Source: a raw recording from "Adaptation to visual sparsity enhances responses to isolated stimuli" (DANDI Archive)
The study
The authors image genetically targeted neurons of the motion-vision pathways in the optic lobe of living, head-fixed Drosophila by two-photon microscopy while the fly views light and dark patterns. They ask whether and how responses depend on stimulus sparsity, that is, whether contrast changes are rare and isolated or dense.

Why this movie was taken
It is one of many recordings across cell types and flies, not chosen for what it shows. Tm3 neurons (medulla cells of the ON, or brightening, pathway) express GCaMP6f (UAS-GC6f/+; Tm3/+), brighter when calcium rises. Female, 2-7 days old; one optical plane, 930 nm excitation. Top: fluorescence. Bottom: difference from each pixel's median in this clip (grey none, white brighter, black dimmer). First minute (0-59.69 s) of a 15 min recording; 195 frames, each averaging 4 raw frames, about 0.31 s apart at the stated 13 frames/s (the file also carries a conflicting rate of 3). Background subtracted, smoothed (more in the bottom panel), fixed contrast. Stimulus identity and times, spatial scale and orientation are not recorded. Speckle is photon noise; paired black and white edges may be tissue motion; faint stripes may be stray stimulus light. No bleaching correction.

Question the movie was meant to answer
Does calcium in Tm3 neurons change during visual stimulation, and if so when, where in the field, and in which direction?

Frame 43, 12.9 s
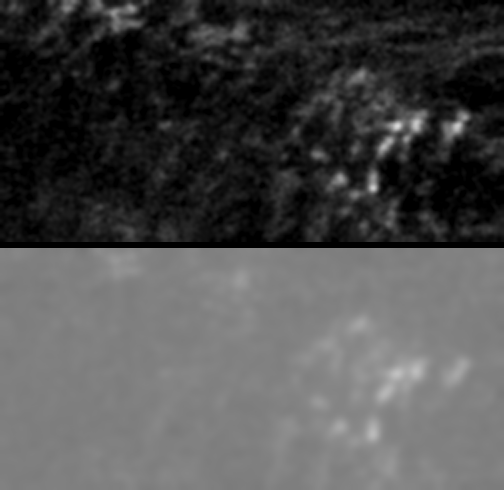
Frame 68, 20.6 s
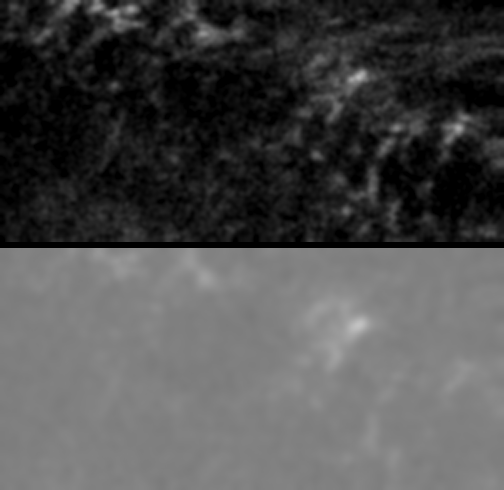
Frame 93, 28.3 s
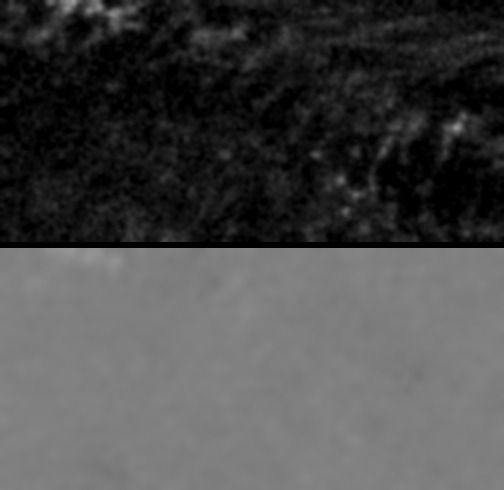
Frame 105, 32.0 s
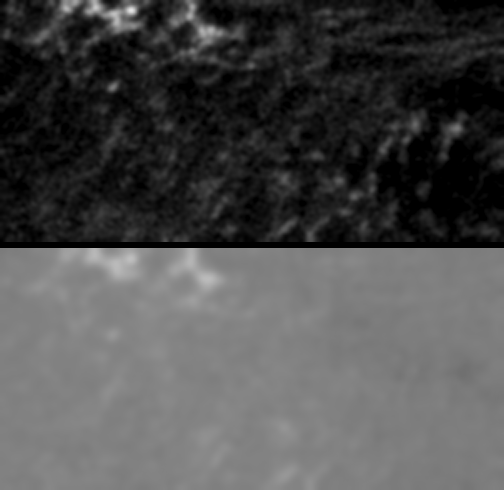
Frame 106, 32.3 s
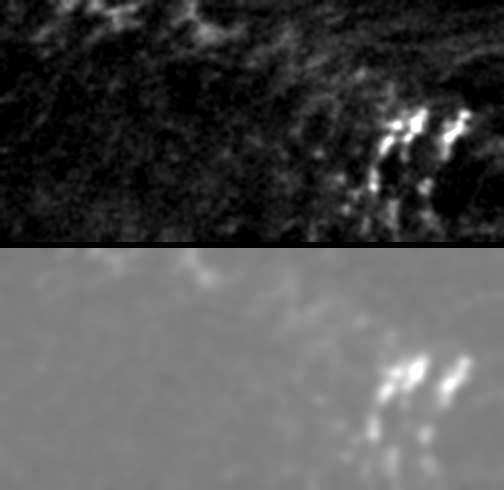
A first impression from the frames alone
The roughly 6 s responses repeat in sets of four, with an apparent cycle near 24.5 s. Seen: the main responses start near 7.4, 12.9, 20.0, 26, 32.0, 37.5, 44.6, 50.2 and 56.3 s. The intervals are about 5.5, 7.1, 6, 6, then 5.5, 7.1, 5.6 and 6.1 s, so their pattern repeats. Spatial order repeats too in three of four positions: edge then gap at 7.4, 32.0 and 56.3 s; gap then edge at 12.9 and 37.5 s; edge then outer rod last at 20.0 and 44.6 s. A small event also matches: the elongated cluster brightens at 10.5-12.0 s and nearly alone at 36.0 s. The 26 and 50.2 s pair matches in time but not in place. Inference: a four-part stimulus cycle, perhaps with different directions, drives the Tm3 cells. The notes describe a 6 s rhythm and order reversals but not this longer cycle. Only about two cycles are visible, so chance or selection of events remains possible.

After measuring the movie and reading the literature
Four-sweep visual stimulus cycle drives fly Tm3 cells
In one fly's Tm3 vision neurons, calcium lights up in a wave about every 6 seconds, the waves run across the tissue in alternating directions, and the timing repeats after four waves (about 24 seconds) as it also does in two of five other recordings, which points to a repeating visual stimulus and not an internal rhythm.

What the main movie alone does not show comes first. With two cycles in a minute, an event-free shuffle of 6.1 s blocks does not single out a four-part order (p=0.11), and the full 15 minutes were not available. The four-part claim rests on event timing in this movie and on repetition in others.

Tm3 cells relay brightening signals and are laid out as a map of visual space, so an object crossing the view should light the tissue as a travelling wave. After the opening transient there are nine waves about 6.1 s apart. All five lag-four intervals are 24.2-24.7 s, 24.44 s within small blocks (n=157), and autocorrelation peaks at 24.6 s.

The waves alternate direction. Onset maps agree between same-parity waves and reverse between opposite ones, in 19 of 19 testable pairs (frames in 21). So direction repeats every two waves, not four. What makes the set four long is the second back-and-forth pair: it arrives 0.34 s late in 33 of 36 blocks and is weaker. The small matching event at 11.7/36.0 s has unpaired neighbours and carries no weight.

Two of five other movies repeat the whole pattern: Tm3 rec_16123878 and Mi1 rec_16123716. Times measured only in the main movie predict responses in both other Tm3 flies (0.002 of shifts do as well) and, after correction for start and a fitted 1.7% clock difference, in that Mi1 fly (0.007). They fail in the T4/T5 clip and the other Mi1 clip (0.67, 0.42), so the test can fail. Shared absolute times across flies argue strongly for an external stimulus.

What swept is untested, because no stimulus record exists and the Methods were not readable. A bar or edge moving to and fro, first light and then dark, is my best guess at about 50%. Four cardinal directions through an oblique plane remain possible: in the main movie the gradient tilts differently in the second pair.

The clip averages four raw frames, so times below 0.31 s are interpolated; the same threshold gave no such delay in Mi1, so averaging alone is unlikely to make it. One plane cannot tell sweep axis. The one-minute excerpt limits cycles. Image motion is about 0.5 px and no frames repeat.

The nearest opened paper uses moving ON and OFF bars in this circuit. What remains here is mostly the experimenters' protocol. One lead: Mi1 (one fly) shows almost no late second pair (0.05 s) where two Tm3 flies show about 0.3 s.

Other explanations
1. Chance or event selection: about 3%. For: event-free block shuffle not significant in main (p=0.11) or 16123906 (0.50). Against: significant in 16123878 and Mi1 16123716; same clock times in other flies.
2. Intrinsic Tm3 rhythm: under 2%. For: extra events occur between sweeps. Against: shared absolute times in different flies, ordered sweeps.
3. Two-part 12 s cycle: about 7%. For: direction alternates with period two; within-direction shuffle does not reject it in main (0.33) or 16123878 (0.11). Against: it is rejected in Mi1 (0.022); lag-2 medians alternate long/short in 7 of 7 positions in main and in 16123878 (long 12.5-12.9, short 11.8-12.1); autocorrelation 0.74-0.81 at 24 s, 0.43-0.45 at 12 s.
4. Four cardinal directions (reader's guess): about 20-25%. For: in main the gradient tilts differently in the second pair (y slope -0.19 and -0.18 against -0.04 and -0.01 s/100 px; intervals do not overlap). Against: no such clear change in 16123878 or Mi1; x slope keeps its sign in all phases of all three movies.
5. Two speeds, sizes or contrasts of one polarity: about 20%. Gradient sizes are similar, which does not decide it.
6. Motion or stray light: under 2%. Shifts about 0.5 px; progressive local sweep.

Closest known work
PMC13211874 (opened, passages only) is the nearest: moving 5-degree ON and OFF bars at 20 deg/s in eight directions, pseudo-randomised, for T4/T5; Mi1 imaged with GCaMP6f to flashes and noise. Same: moving light/dark bars, two-photon imaging, same circuit. Differs: random order, not Tm3, no four-part cycle. Left as new: only the fixed order and period in this dataset, which is protocol and not biology.
PMC8371135 (opened, passages only): flickering ON and OFF bars at fixed positions for Tm9 receptive fields. Differs: OFF-pathway cell, no sweeps.
PMC6123681 (abstract only, checks, not opened): humans and cat cortex respond faster to slow moving light than dark bars; a lead only.

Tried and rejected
Argmax latencies in wide windows gave no lag structure; replaced by interpolated half-rise in high-SNR blocks. Amplitude maps are hardly cycle-specific (lag 4 0.66 against 0.54-0.59 in main; 0.66 against 0.58-0.75 in 16123878) and not used. Event-free block shuffle failed in main, 16123906, T4/T5 and Mi1 16123771. Rec_16123906: no 24 s map peak, permutation p=0.059, lag-2 order untestable in most events. T4/T5 has a very small map peak at 24.9 s (0.09) but does not follow the schedule. Lag-4 field-mean differences in 16123906 spread from 23.99 to 25.64 s. In the first submission the Mi1 movie with the cycle was misnamed; it is rec_16123716 (opened).

